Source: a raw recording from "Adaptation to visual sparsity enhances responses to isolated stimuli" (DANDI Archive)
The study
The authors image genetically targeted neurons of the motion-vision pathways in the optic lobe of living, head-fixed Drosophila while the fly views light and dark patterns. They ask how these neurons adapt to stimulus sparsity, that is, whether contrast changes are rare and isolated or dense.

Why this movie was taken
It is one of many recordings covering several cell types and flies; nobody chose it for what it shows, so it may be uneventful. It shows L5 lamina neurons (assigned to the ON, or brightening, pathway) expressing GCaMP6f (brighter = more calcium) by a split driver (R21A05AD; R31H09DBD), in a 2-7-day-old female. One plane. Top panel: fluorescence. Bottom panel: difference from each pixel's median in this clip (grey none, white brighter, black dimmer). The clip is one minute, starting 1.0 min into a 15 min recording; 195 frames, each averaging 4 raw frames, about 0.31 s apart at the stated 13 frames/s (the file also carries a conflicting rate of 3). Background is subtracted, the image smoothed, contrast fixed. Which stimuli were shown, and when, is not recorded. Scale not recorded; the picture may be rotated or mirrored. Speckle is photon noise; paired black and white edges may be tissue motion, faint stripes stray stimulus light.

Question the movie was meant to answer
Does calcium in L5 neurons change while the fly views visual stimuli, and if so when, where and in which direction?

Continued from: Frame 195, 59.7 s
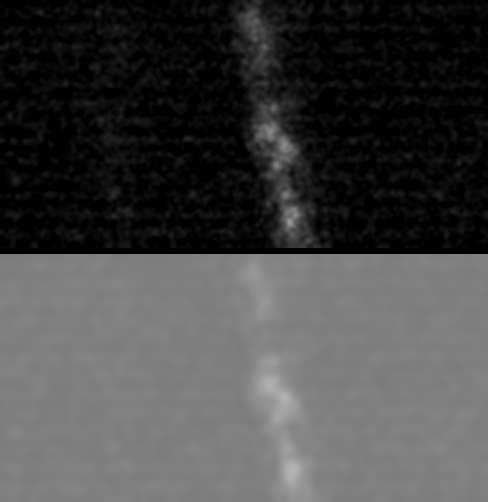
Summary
L5 neurons carry signals column by column into the medulla. In the working model, brightening inhibits L1, which releases less glutamate, so L5 terminals depolarise and admit calcium, reported by GCaMP6f. The movie does not test L1's part.

The terminals began high (0.0 s), cleared by about 2 s, then mostly alternated several-second lulls with brief responses. Four responses travelled across columns of both strata, at about 10-12, 21-24, 29-31 and 39-40.6 s. The first and fourth ran one way along the columns, the second and third the other, each crossing the visible columns in about 0.4 to 0.9 s. A small response stayed in mid-stratum at 36.9 s. At 40.6 s stray light stepped up and stayed; within about 0.3 s nearly all columns rose together, then fell although the light remained. From 45.5 s calcium rose repeatedly, every second or two, to about a third to just over half of the sweeps' peaks, without reaching its floor, ending modestly raised at 59.7 s.

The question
Yes, L5 calcium changes, mainly as transient increases followed by returns toward a low state. They are strongest in the beaded stratum; the weaker stratum takes part in every sweep. Column-ordered rise and decay in both directions (10.5-11.7, 21.5-22.8, 29.2-30.8 and 39.1-40.6 s) and a synchronous response (40.9-41.5 s) are too large, one-sided and orderly for movement alone.

Whether stimuli cause it is answered only in part. Moving edges or bars would explain the sweeps, and the response just after the light step points to brightening. The long lulls fall when stray light is lowest. Without stimulus timing, dimming is not excluded for every event. Peaks are smaller when responses are dense, but contrast may also have differed, so adaptation to sparsity cannot be tested.

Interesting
1. Sweeps cross the same columns in either order, and clearance reverses too. L5 columns probably follow a moving feature locally, without strong direction selectivity. Confidence is fairly high for the order, moderate for the interpretation. Map each column's receptive field, then present bars in opposite directions at several speeds.

2. The weak stratum leads the strong one by about 0.5 s in the first sweep, lags by about 0.6 s in the second, and matches it within 0.1 s in the third and fourth. Slower or faster calcium handling would shift it the same way each time, so the two levels cut here probably belong to columns with offset views. Confidence is moderate. Image both levels in volume, map receptive fields at each, and test whether the delay disappears within single columns.

3. After the light step L5 responds within about 0.3 s and then falls while the light stays on; later peaks occur with stray light nearly constant. L5 may therefore signal local increments rather than light level. Confidence is moderate for the transient, low for its cause. Present isolated bright and dark steps at sparse and dense rates with contrast held fixed, with and without L1 silenced.

